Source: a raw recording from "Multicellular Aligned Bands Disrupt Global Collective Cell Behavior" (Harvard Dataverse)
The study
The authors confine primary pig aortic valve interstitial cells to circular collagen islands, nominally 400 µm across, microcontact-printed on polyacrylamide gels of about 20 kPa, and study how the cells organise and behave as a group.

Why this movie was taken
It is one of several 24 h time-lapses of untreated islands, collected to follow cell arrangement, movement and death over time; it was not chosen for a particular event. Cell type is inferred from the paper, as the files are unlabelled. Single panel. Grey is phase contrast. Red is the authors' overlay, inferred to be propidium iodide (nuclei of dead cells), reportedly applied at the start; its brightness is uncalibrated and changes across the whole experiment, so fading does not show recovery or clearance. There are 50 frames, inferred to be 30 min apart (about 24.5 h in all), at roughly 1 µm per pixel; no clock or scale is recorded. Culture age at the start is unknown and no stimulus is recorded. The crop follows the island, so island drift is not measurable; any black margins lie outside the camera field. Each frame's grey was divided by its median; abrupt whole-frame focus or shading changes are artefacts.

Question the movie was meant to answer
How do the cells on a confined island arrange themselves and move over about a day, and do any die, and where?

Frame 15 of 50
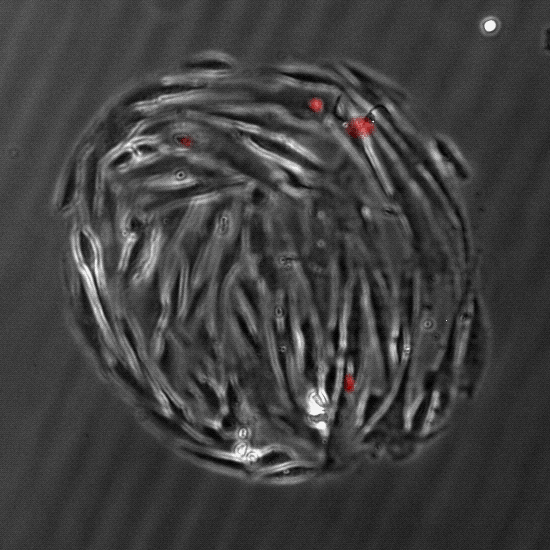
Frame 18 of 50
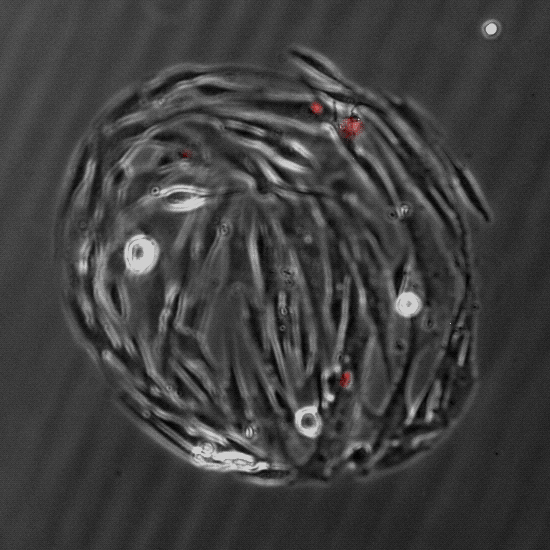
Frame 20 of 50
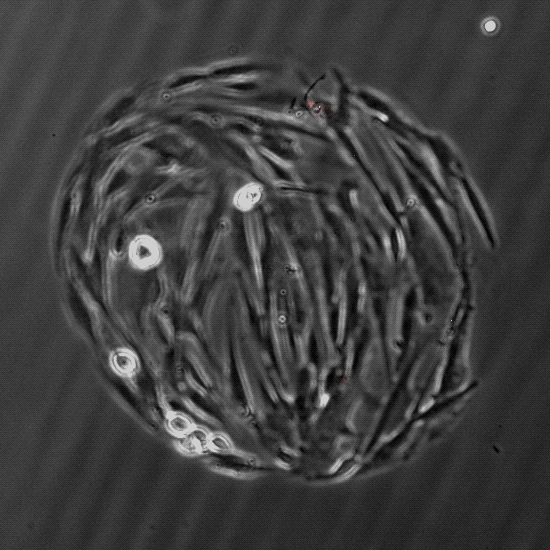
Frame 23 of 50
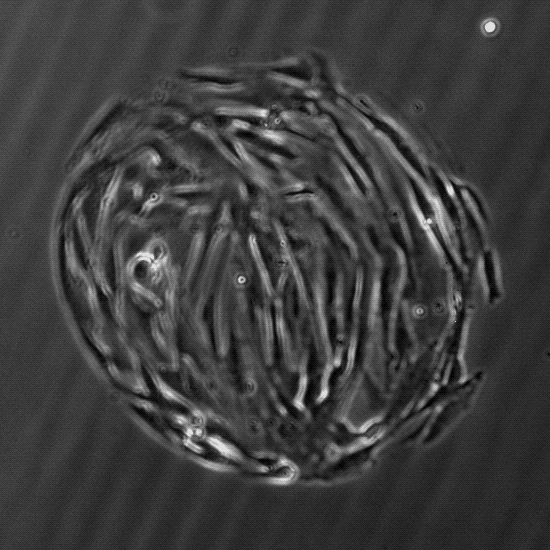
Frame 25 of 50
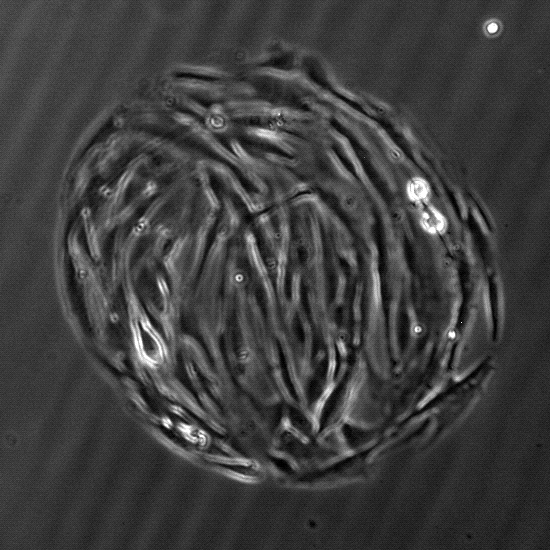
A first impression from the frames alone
A rounded cell seems to slide about 50 µm along its own thin process within one interval. Seen: in frame 19 a bright two-lobed body carries a long thin process running along the arc/interior boundary. In frame 20 one compact round body sits about 50 µm away on the line of that process, and it is still there in frame 22. A thin dark strand lying across the interior cells is visible near this place in later frames (about 24-28). Established: rounded mitotic cells stay tethered by retraction fibres. Inference: a rounded cell may be reeled along a surviving tether, so a daughter could relocate several cell widths before respreading. That would be a mixing route separate from crawling. One body flattening while a neighbour rounds would look the same at 30 min sampling.

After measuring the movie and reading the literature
Sliding daughter cell, or a neighbour rounding up?
A cell that had just split in two disappears, and half an hour later a smaller round cell sits about 50 micrometres away at the end of its thin tail; this happened once in 16 divisions checked, and a neighbour rounding up there by chance explains it at least as well as sliding.

The decisive test, following the cell through the interval, cannot be run: frames are inferred to be 30 min apart, with no nuclear label, and no frame catches a body on the way. The tests I could run weaken the sliding reading.

What is seen: beneath the upper-left arc a spindle cell rounds in frame 18 and is a two-lobed body with a thin dark tail in frame 19. It looks like an ordinary division. In frame 20 it is gone, and one compact body lies 52 px away, exactly on its axis at the tail's end; it stays to frame 22 and is gone in frame 23. From the nearer lobe the distance is about 40 px. Drift is 2 px, so registration, focus and display scaling do not create the change. The 30 min excerpting of continuous events, however, could create the appearance of sliding, and projection to one plane hides which cell lies above which.

Of 16 clear pairs checked, this is the only one that might show a slide. In the other 15 no daughter had to slide. In three of six pairs in movie 12-2, a new round body appeared 48-58 px away in the next frame; one lay 7 degrees off the axis, where a bright spindle cell was already waiting. From these counts about 0.36 on-axis coincidences would be expected in 16 pairs. My earlier estimate of 0.02-0.05 was too generous to sliding.

Two other supports also shrank. The new body has 48-58% of the pair's area, as a daughter should, but 8 of 24 unrelated bodies that appeared abruptly are as small. Its site was dim beforehand, dimmer than all four comparable sites in this movie, but 2 of 24 sites across three movies were dimmer still, and 4 of 24 by island quantile. What remains for sliding is exact alignment, position at the tail's end, and no visible spindle there in frame 19.

I therefore put a neighbour rounding at 0.5, one daughter sliding at 0.35, and a whole-cell move or loosened cell at 0.15. Tether pulling is untested, as is any role in mixing. The later strand may be a neighbour's process, present before the event.

The nearest known paper opened is PMC7614879: daughters respread along retraction fibres, sometimes unequally. PMC5702049 reports tether-linked sister separation. If real, only the distance and still-round state here would be new. The source paper could not be opened; its record does not mention this. Imaging every 1-2 min with labelled nuclei would decide.

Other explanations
A. One still-round daughter moved about 40 px along the mother's tail while its sister flattened, about 0.35, 1 of 16 pairs. FOR: on axis, at the tail's end; 48-58% of the two-lobed area; dim destination beforehand. AGAINST: the sister is never identified; other pairs do not do this (0 of 15); staying round for at least three frames is unusual; half size is not special, since 8 of 24 other abruptly appearing bodies are 627 px2 or smaller; a dim destination is not special across movies, since 2 of 24 are dimmer by brightness and 4 of 24 by island quantile. Pulling by a tether is untested. B. The two-lobed body was one deforming cell that retracted to its tail end, about 0.1. FOR: needs no missing sister. AGAINST: halved area, telophase look. C. A loosened or dying round cell drifted there and left by frame 23, about 0.05. FOR: it shrinks and vanishes. AGAINST: it stays within about 12 px over three frames. Red cannot settle death here. D. Drift, focus or splice: negligible (2 px shift).

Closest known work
Nearest: PMC7614879 (opened by passages). Same: retraction fibres persist in mitosis and guide daughter respreading, and sisters can respread unequally (rare in controls: ratio below 2 in 97.5%). Differs: MCF10A epithelium; no still-round daughter travelling along a tail in the passages read. PMC5702049 (opened by passages): asymmetric basal tethering contributes to separation of sisters. Differs: gut organoid epithelium, sisters about 13 um apart. PMC7619237 (opened by passages): elongated cells may keep processes through mitosis; elongated cells that do round retract more. Differs: no sliding of a rounded daughter in the passages read. PMC10165398 (abstract only): cells can round outside mitosis. Mitotic somal translocation in outer radial glia is a remembered lead; search a check, no paper opened. Left as new, if real: the distance (about 40 px) and the still-round state in a confined mesenchymal layer.

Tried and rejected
Tests that came out against sliding: (1) destination brightness. My first comparison used nine hand-picked bodies, several of them already round or bright at that site, so it was unfair; against all 24 abruptly appearing bodies the claimed site is not extreme (2 dimmer by brightness, 4 by quantile). (2) Half size: 8 of 24 unrelated abrupt bodies are as small. (3) Chance: the first estimate of 0.02-0.05 assumed bodies fall uniformly over the island; from bodies actually seen near pairs it is about 0.36. (4) Repeats: 0 of 15 other pairs. Also: drift rejected; kymographs show an abrupt step and cannot show travel. The automated detector also picks up bright edges in sharp frames, so its counts are not division counts. Tests that could not be run: 1-2 min imaging, nuclear or membrane labels, tether cutting.

